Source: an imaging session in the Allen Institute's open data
# The mouse's state changes which VIP cells answer a missing image

The VIP interneurons of visual cortex are best known for firing when a mouse runs. In this mouse they switched, for minutes at a time, between near silence and strong activity. They were most active in aroused spells, when the pupil was wide and the animal had largely stopped doing its task. Its wheel registered almost nothing, but a steady rocking of the brain suggests that it was walking.

These switches exposed differences within a cell class that is often treated as one unit. All 26 cells became active when an expected image failed to appear, but they did so under different conditions. Some responded two to three times as strongly during arousal. Others lost the response during arousal and responded best when the mouse had gone quiet. A signal that looks uniform when averaged over the hour was carried by a changing set of cells.

## The circuit and the experiment

VIP cells are inhibitory neurons named for the vasoactive intestinal peptide they express. Other work has shown that they mainly inhibit somatostatin interneurons, which in turn inhibit the dendrites of excitatory pyramidal cells. Active VIP cells can therefore release pyramidal cells from inhibition. Somatostatin cells inhibit VIP cells in return, so the two classes compete. Acetylcholine and input from other cortical areas can tip that competition towards VIP cells.

The cells described here lay 175 micrometres deep in the primary visual cortex of a four-month-old male mouse. They expressed the calcium indicator GCaMP6f and were imaged 31 times a second. Of 39 outlined objects, 26 were clear single cell bodies, and the numbers below refer to these. Activity is given as the percentage rise in fluorescence above a cell's resting level (ΔF/F), which includes background signal and so understates changes in dim cells. Noise alone gives a silent cell a reading of a few percent.

The head-fixed mouse watched one of eight natural images flash for a quarter of a second, every three quarters of a second, and earned water by licking when the image changed. It knew the images from 14 earlier sessions. On 170 occasions a flash was omitted and the screen stayed grey. Five minutes of grey screen preceded and followed the hour of task, and the session ended with ten showings of a 30-second film. The mouse performed poorly, catching 58 of 213 changes and often licking too early.

## 1. VIP cells switch on in aroused spells, when the mouse is off task and probably walking

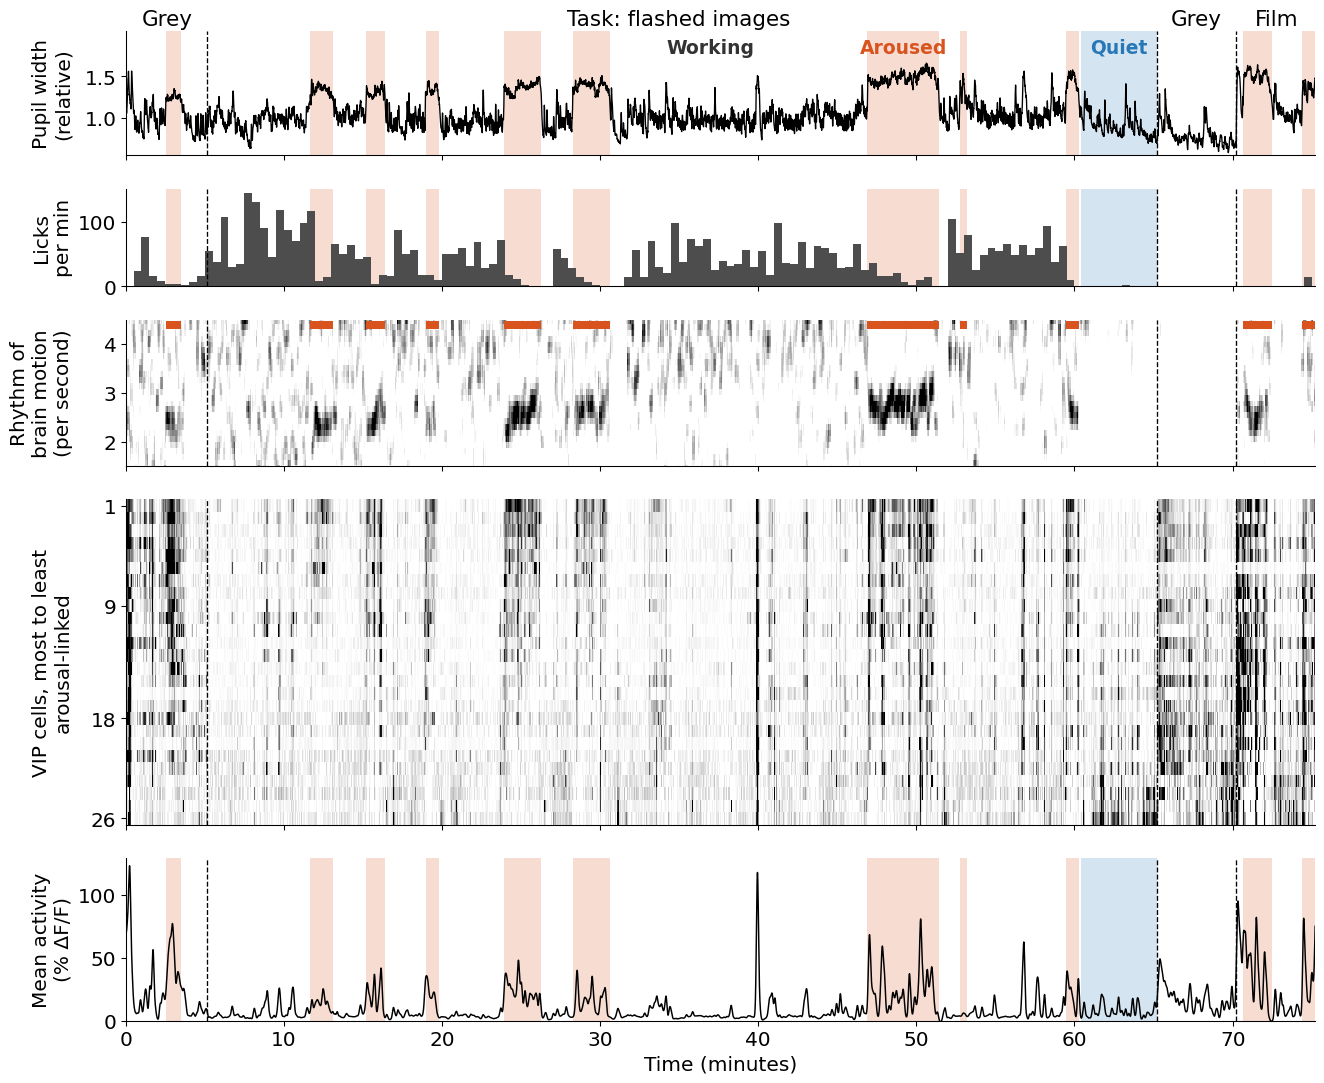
The figure shows the whole session, with each cell as a row in which darker means more active. Eight times during the task, the pupil widened and stayed wide for between 27 seconds and four and a half minutes. These aroused spells, shaded orange, filled 23% of the hour, and the pupil was on average 40% wider in them. Most of the remaining time is called working here, because the mouse usually licked often. In the last five minutes of the task, called quiet, it stopped licking and its pupil shrank.

Mean VIP activity rose from 6% while working to 21% during arousal. Seventeen of the 26 cells increased their activity by more than chance alignments with the spells would produce. Seven showed no reliable change, and two became slightly less active. The most strongly recruited cell went from 16% to 138%.

Meanwhile licking fell from 52 to 17 licks a minute, and the share of changes caught fell from 39% to 18%. Mistaken licks at repeated images also fell, from 23% to 5% of opportunities. The aroused mouse was thus less inclined to respond, and there is no sign that it saw less well. High VIP activity did not mean engagement in the task.

The wheel sensor registered only half a metre in the hour, but the mouse was not still. In seven of the eight spells its brain rocked about 2.5 times a second, which appears as a dark band in the third panel. The eye camera picked up the same rhythm, which was independent of the flashes and absent during work. This is about the pace of a slow stride, and the sensor crept forward through most of the spells, as if it were slipping or the wheel sticking. With no view of the legs, walking remains an inference, and arousal here always includes this movement.

Locomotion is known to recruit VIP cells through acetylcholine acting on nicotinic receptors (Fu and colleagues, 2014). That pathway is the likeliest explanation here, although acetylcholine was not measured.

## 2. Licking and reward widen the pupil but barely recruit the cells

A widening pupil was not enough to activate these cells. In 329 unrewarded bouts of licking, the pupil dilated by 13% within about a second, while mean VIP activity rose by only half a percentage point. These dilations were small, but one of the eight aroused spells makes the same point with a large one. It was the shortest, and the only one with increased licking and no stepping rhythm. It was also the only one in which VIP activity failed to rise.

Water did not excite the cells either. In the two seconds after the 58 rewards, no cell reliably increased its activity and ten decreased it. The population fell by 5 points on average, although by only 1 point after a typical reward. Activity also drifted down after missed changes, so the absence of excitation is firmer than the decrease.

This contrasts with the finding that reward activates most VIP cells across the cortex, including visual cortex, while mice first learn an auditory task (Szadai and colleagues, 2022). One guess is that the reward response belongs to early learning and had faded in this experienced animal.

## 3. Every cell ramps up when an image is omitted

VIP cells are known to ramp up between familiar images and to climb further when one is omitted (Garrett and colleagues, 2020). All 26 cells did so after omissions, by 9.6% on average. Activity peaked 0.81 seconds after the missing image was due, about 60 milliseconds after the next real image appeared, and then fell.

The response did not depend detectably on which image was missing, and it occurred whether or not the mouse licked. It did not wear off over the hour. While the mouse was working, it averaged 6% in the first quarter of an hour and 10% in the last.

Single omissions were much less dependable than the average suggests. Only 42% produced a population response clearly outside the range seen with ordinary flashes. The strongest tenth of omissions supplied 42% of the summed response.

The ramp need not signal surprise. In the most arousal-linked cells during arousal, activity was already climbing before each ordinary flash, by 3.6% over the last quarter of a second. The flash cut this climb short, and an omission let it continue. Electrical recordings in this task likewise show firing that ramps without interruption through the moment of omission (Nitzan and Buzsáki, 2025). A simple mechanism would be that each image triggers inhibition of VIP cells, from which they recover until the next image arrives. Because the flash timing never varied, this session cannot separate such recovery from learned anticipation.

## 4. Arousal shifts the omission response from some cells to others

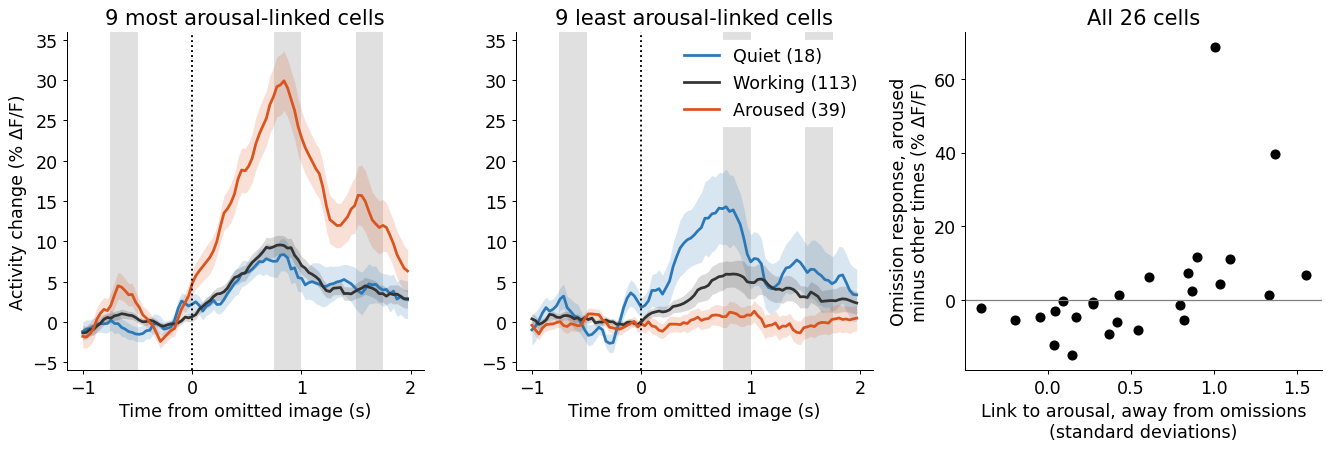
The cells can be ranked by how strongly arousal raised their activity at times away from omissions. The figure compares the top nine with the bottom nine. Grey bars mark real images, shaded bands show standard errors, and the key gives the number of omissions in each state.

The nine most arousal-linked cells responded to omissions with a rise of 7% when the mouse was quiet, 8.5% when it was working and 25% when it was aroused. The nine least linked cells ran in the opposite order: 12% when quiet, 5% when working and 0.8% when aroused, the last indistinguishable from zero. The eight cells in between responded about equally during work and arousal, at 10% and 9%, and reached 25% in the quiet period.

Across all 26 cells, the link to arousal predicted how arousal changed the omission response, with a rank correlation of 0.70. The contrast between the groups appeared in both halves of the hour. It exceeded every contrast obtained by sliding the aroused spells to other positions in the sequence of omissions. Two cells supplied much of the large increase, but the other seven in the top group still doubled their response. The group's background activity rose about fourfold in arousal, and its response may simply scale with that drive.

The loss of response in the bottom group is the weaker half of the result. These cells had small responses to begin with, and the difference between work and arousal was only modestly significant (p = 0.03). The quiet period held just 18 omissions and came last, so its effect cannot be separated from elapsed time or satiety.

The ordering persisted outside the task. The cells' pattern of shared fluctuations during the grey screens and film predicted the shift in omission responses with a correlation of 0.81. During the task, pairs within the top group correlated at 0.55, against 0.19 for pairs drawn from opposite groups. The cells formed a gradient without a sharp division, and position on it was unrelated to their brightness or their location in the tissue.

Molecular subtypes of cortical interneurons are known to differ in how brain state affects them, in step with the acetylcholine receptors they express. At least one VIP type is less active during running (Bugeon and colleagues, 2022). The gradient here could reflect such subtypes. Alternatively, strongly recruited VIP cells might inhibit their VIP neighbours. Both are guesses. If the cells at the two ends contact different targets, the same gap in the visual stream would disinhibit different parts of the circuit depending on the animal's state.

## 5. Image responses are small, late and shared

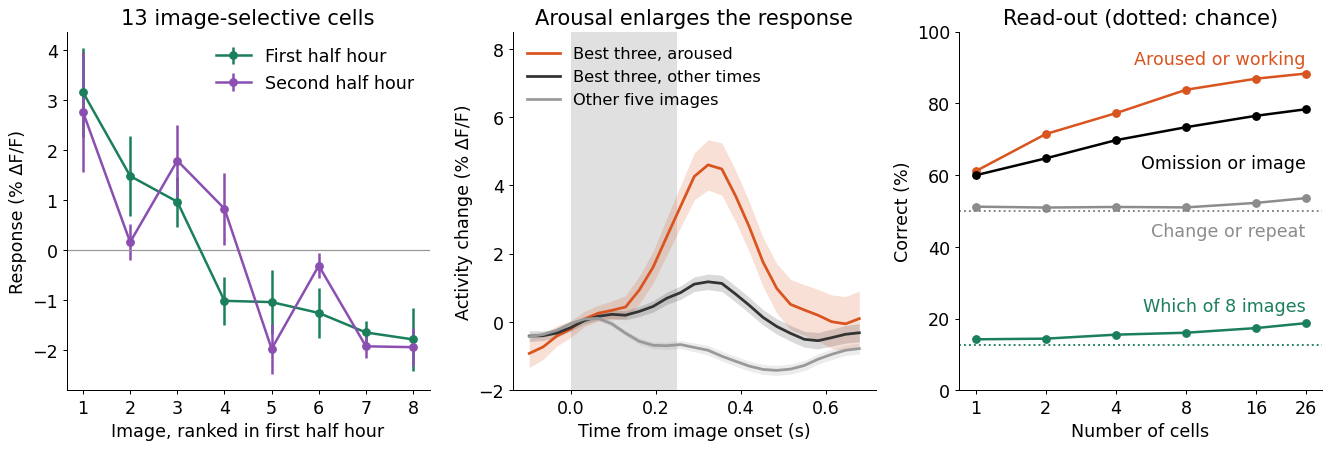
Thirteen of the 26 cells responded differently to the eight images. They largely agreed about which were best: 11 of the 13 preferred one of the same three images, and six preferred the very same one. The best image raised their activity by about 3%, while the worst lowered it by about 2%. The excitation developed slowly and peaked about 0.32 seconds after image onset, when the image had already gone.

Arousal enlarged these responses. The three best images evoked about 4% during aroused spells and 1% at other times. The other five images evoked small decreases in both conditions. Arousal therefore widened the difference between effective and ineffective images.

Preferences were broadly stable, as the left panel shows. A selective cell's responses to the eight images in the first half hour correlated with those in the second at a median of 0.76. Only seven of the 13 kept exactly the same favourite, but random divisions of the session typically gave five, so this looks like measurement noise and not drift. Repetition caused little adaptation over seconds. The three best images evoked 1.8% on their first flash and 1.5% over the next ten.

Shared preferences are what one would expect if each VIP cell pools input from many nearby pyramidal cells and reports how a picture drives this patch of cortex as a whole. VIP cells are also known to favour low contrast (Millman and colleagues, 2020), so the effective images may have had weak contrast at this spot in the visual field. The pictures were not available to test that.

## 6. A few cells reveal the animal's state, but all 26 say little about the task

The right panel above shows what a simple linear read-out could recover from a single flash cycle, tested on data it had not been trained on. For two-way choices, chance is 50%.

One randomly chosen cell distinguished arousal from work 61% of the time. Four cells reached 77%, eight reached 84% and all 26 reached 88%. The best single cell reached 85% by itself. Omissions were told from ordinary flashes with 60% accuracy by one cell, 73% by eight and 78% by all.

Image identity was barely available. The whole population named the right image 19% of the time, reliably but only slightly above the chance level of 12.5%. The event that earned reward, a change of image, was recognised 54% of the time, barely above chance. No cell responded reliably more to a change than to a repeat. Nor did the population reliably distinguish changes the working mouse caught from those it missed.

Adding cells brought diminishing returns, probably because they fluctuated together, with an average pairwise correlation of 0.40. In the most extreme case, 40 minutes into the session, a brief dilation without the stepping rhythm came with an eight-second burst. At its peak, 24 of the 26 cells were in the top 1% of their task activity. Such a population is suited to setting the local level of inhibition. The detailed comparison of one picture with the next presumably happens in other cells.

## 7. The flashing images hold the population down

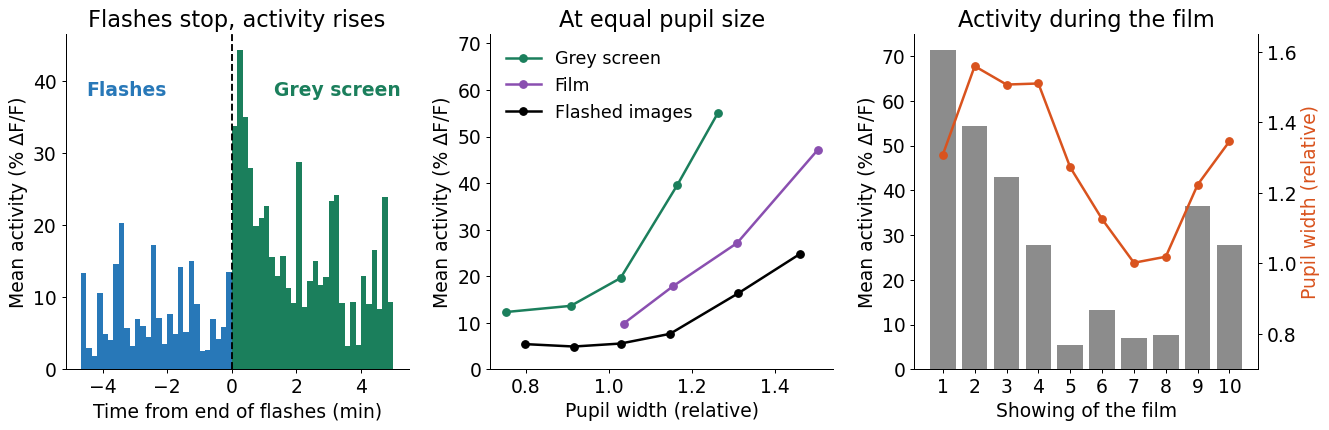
When the task ended and the screen stayed grey, VIP activity rose within a few seconds. It averaged 18% over the next five minutes, against 8% over the preceding five, and was higher in 22 of the 26 cells. The mouse had already stopped licking, so the end of licking cannot explain the rise. A brief dilation accompanied the first surge, but activity was still 14% over the last four minutes, with the pupil 17% narrower than in the quiet period.

The reverse happened when the task began. Activity fell from 8% in the last minute of grey to 3.5% in the first minute of flashes, even though the pupil widened. At matched pupil sizes, the cells were two to five times as active in front of a grey screen as in front of the flashing images. These are only two transitions, but both suggest that the sequence suppresses VIP cells continuously. No new images were shown, so whether familiarity matters is untested. The omission ramp may be the start of the cells' return to a higher resting level. Somatostatin cells driven by the large images are the obvious candidate for the inhibition, though they were not recorded.

In the film, 25 of the 26 cells followed particular moments across showings, but their overall level largely followed the animal's state. The pupil more than doubled in width as the film began, and mean activity reached 72% on the first showing. It fell to 5% on the fifth, as the stepping rhythm ended, and recovered to 37% on the ninth, when the pupil widened again. At the working pupil size, activity was 10% during the film, between the 5.5% of flashes and the 20% of grey, although the film's brightness may itself affect the pupil. Activity halved between the second and fourth showings with the pupil steady. This need not be habituation to the film, because it also halved early in the longest aroused spell of the task.

## How far this goes

These are 26 neighbouring cells in one mouse on one day. The recording was well aligned with events, since the cells turned down promptly at image onset and the tissue moved in time with licks. The arousal effect, the omission responses, their shift between cells and the rise on grey screen all survived subtracting the entire glow of surrounding processes. The number of image-selective cells fell from 13 to nine under that stricter treatment. Some cells slowly brightened or dimmed by up to about 30%, but such drift cannot produce states that repeatedly alternate. Shifts in focus could account for the two small decreases with arousal.

Within those limits, the session suggests that two influences govern these VIP cells. The image stream holds them down, and sustained arousal, probably with walking, lifts many of them up. A gap in the stream briefly releases them, and the animal's state helps determine which cells respond. What this does to pyramidal cells, and whether it contributes to the mouse's withdrawal from the task, was not measured.

